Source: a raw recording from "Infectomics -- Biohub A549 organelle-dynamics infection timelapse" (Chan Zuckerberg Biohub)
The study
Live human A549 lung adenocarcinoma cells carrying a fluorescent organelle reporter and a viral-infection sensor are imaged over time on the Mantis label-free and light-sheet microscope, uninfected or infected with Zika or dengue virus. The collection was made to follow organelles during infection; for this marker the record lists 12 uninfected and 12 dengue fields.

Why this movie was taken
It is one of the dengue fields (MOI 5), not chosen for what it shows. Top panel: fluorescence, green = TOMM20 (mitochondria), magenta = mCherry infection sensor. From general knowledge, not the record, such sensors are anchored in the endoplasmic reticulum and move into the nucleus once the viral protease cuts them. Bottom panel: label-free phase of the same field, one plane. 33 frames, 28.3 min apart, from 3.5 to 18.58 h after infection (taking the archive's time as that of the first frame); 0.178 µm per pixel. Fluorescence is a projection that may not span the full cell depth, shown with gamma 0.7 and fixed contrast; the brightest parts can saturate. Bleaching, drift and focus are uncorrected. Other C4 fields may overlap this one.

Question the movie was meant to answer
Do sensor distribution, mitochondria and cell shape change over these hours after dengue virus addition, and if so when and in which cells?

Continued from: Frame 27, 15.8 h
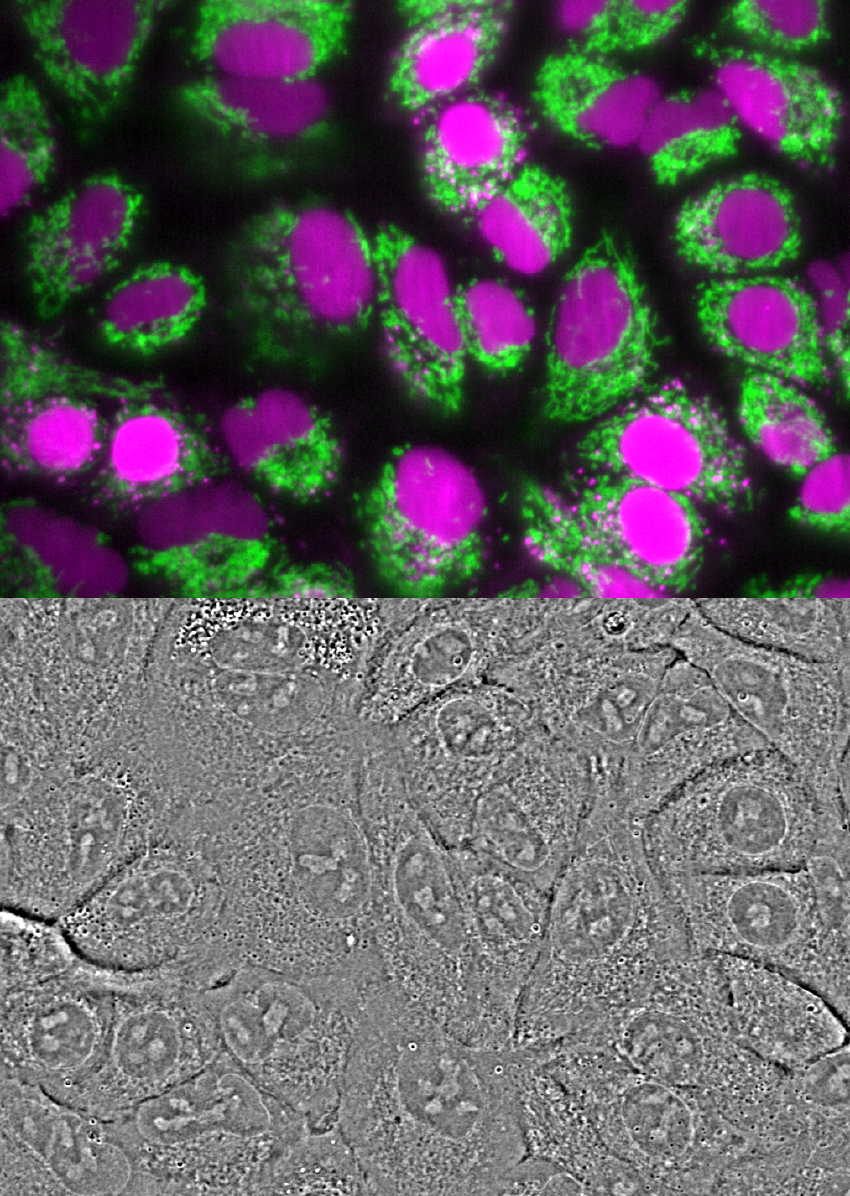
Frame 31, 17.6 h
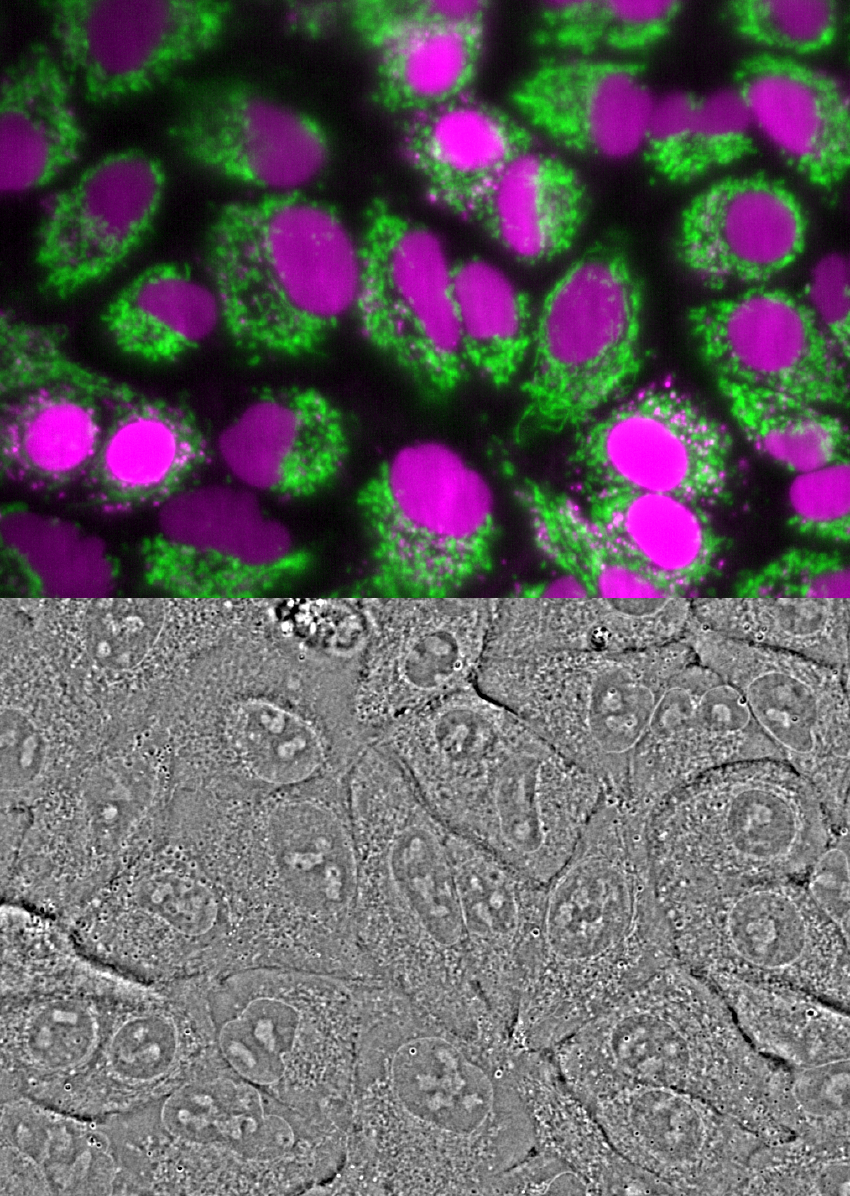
The first probable cell death breaks the pattern of healthy spreading. The upper-left cell against the field edge has been packed with coarse refractile granules, perhaps lipid droplets or vacuoles, since the movie began, so that texture alone was no warning. By 16.2 h it has contracted into a granular ball, and its mCherry-positive nucleus has shrunk to about half its area; by 16.7 h only a small round mCherry body is left in view, and its fluorescence then fades, through leakage or lifting out of focus. This collapse within about half an hour, without daughters, suggests apoptosis or lysis more than mitosis. Its nuclear sensor was only moderate, while the brightest cells survive, so death does not simply track sensor release, and a dengue cause is unproven. Its neighbour below stays attached and spread.

Elsewhere nuclear mCherry mostly holds level; saturation hides any rise in the brightest nuclei. The right-hand of the two upper-right daughters has a nucleus, already notched at 15.8 h, that becomes clearly two-lobed without rounding, and the upper central daughter's nucleus narrows beside its mitochondrial cluster, probably through cytoskeletal squeezing. Long TOMM20 threads persist in the right central neighbour.

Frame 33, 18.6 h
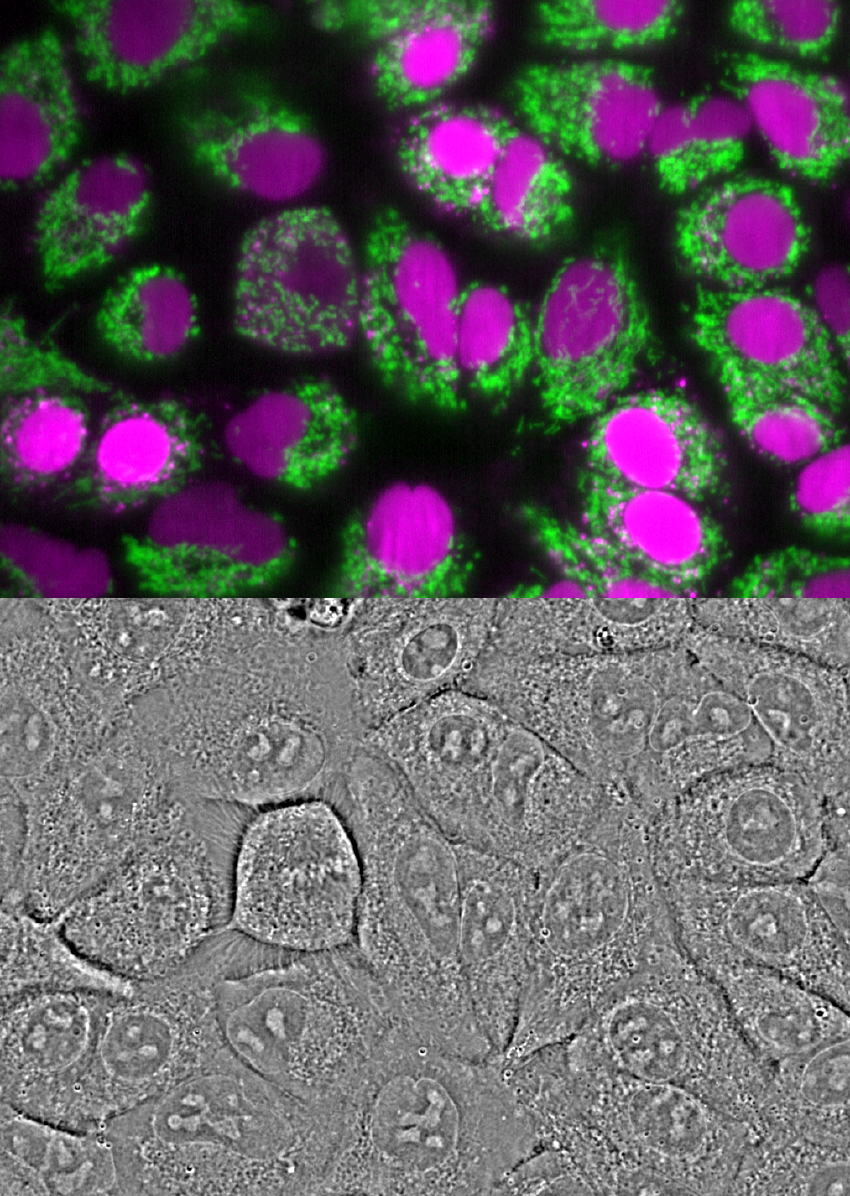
A sensor-positive interphase cell, the large one left of the central daughters, enters mitosis, so mCherry release has not blocked its cycle. Its nucleus is still filled and intact at 18.1 h; by 18.6 h the envelope has probably broken down, because mCherry is diluted through the rounded cell and phase shows a central band, probably chromosomes aligning at metaphase. Fine retraction fibres still tie it to its former footprint. Its mitochondria are now short, separate pieces dispersed around the spindle region; in other cells CDK1 activates the fission protein Drp1 at this stage [PMC7998912], so this is probably mitotic fragmentation rather than viral damage.

The small cell to its left draws in its margin but keeps a filled nucleus. Elsewhere nuclear mCherry mostly holds level and TOMM20 networks persist. Over the movie, sensor release rose mainly from about 9 to 16 h, at different times in different cells, without field-wide mitochondrial collapse or rounding. Nuclei in three uninfected fields stayed dark throughout, so dengue protease is the best explanation, although those fields share one well.

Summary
A549 cells carry mCherry on an ER-anchored sensor; cutting the anchor should free it for nuclear import, while TOMM20 marks mitochondria. From 3.5 to about 8 h, cells mostly migrated, divided and respread, with only faint, uneven nuclear mCherry. From about 9 to 16 h, mCherry accumulated in intact interphase nuclei: first the central neighbours, then the lower-right pair, which roughly doubled from 10.6 to 12.5 h and saturated by 13.9 h, the upper-edge pair, saturated by 15.3 h, and the lower central cell by 15.8 h. By then almost every nucleus held some, in very different amounts. Mitosis redistributed the freed pool. The middle central cell lost its nuclear signal at 13.9 h, and its daughters' nuclei had refilled by 14.8 h. Mitochondria moved around nuclei and fragmented in a cell at metaphase at 18.6 h, but interphase networks persisted. One upper-left cell, full of coarse granules since 3.5 h, probably died at 16.2 h; the granules need not be viral damage.

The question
For the sensor, the answer is yes. Nuclei dim at 3.5 and 7.3 h are filled by 12.5 h and often brighter at 15.8 h, most strongly in high expressers. Filled nuclei covered about 14% of this field by 18.6 h and about 12% of a second dengue field from the same well, but at most 0.2% of three uninfected fields over the same hours. Uninfected cells also divided, and the daughters checked rebuilt dark nuclei. Background cleavage and mitosis alone are therefore unlikely, and dengue protease is the best explanation. A comparable sensor began moving to nuclei about 8 h after dengue infection and not in mock cells [PMC9640912]. The uninfected fields share one well, and no viral protein is shown in individual cells. Mitochondria show no field-wide collapse, and overall TOMM20 signal stays about level, as it does in uninfected fields; subtler remodelling was not measured. Shape changes mostly follow division and migration, as in the 18.6 h metaphase cell, apart from the single probable death.

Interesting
1. Daughters of cells with a large freed pool refill their nuclei within about half an hour, whereas interphase nuclei fill over hours; the upper-right daughters, with a small pool, also fill slowly. Release, rather than import, probably limits the sensor, so division could distort infection timing. Fairly confident; test with a cleavage-resistant sensor, a protease inhibitor and alignment of traces to mitosis.

2. Strongly refractile cytoplasmic granules fall by more than half outside the dying cell. Dengue depletes lipid droplets through autophagy in other work [PMC3185800], but these granules are not identified as droplets, and the count also falls by 20 to 40% in uninfected fields and by about a fifth in the second dengue field. Focus or ordinary metabolism may therefore explain much of it. Low confidence; test with a lipid dye, focal stacks and autophagy inhibition.

3. Some interphase nuclei become lobed beside mitochondrial clusters: the small lower-left cell by 12.5 h, and an upper-right daughter, notched at 15.8 h and two-lobed by 17.6 h. Cytoskeleton or an expanded perinuclear ER, perhaps a replication site, could press on the nucleus; ordinary A549 variation is also possible. The shapes are clear, the cause uncertain; test by scoring lobing against viral double-stranded RNA, tubulin and vimentin staining.

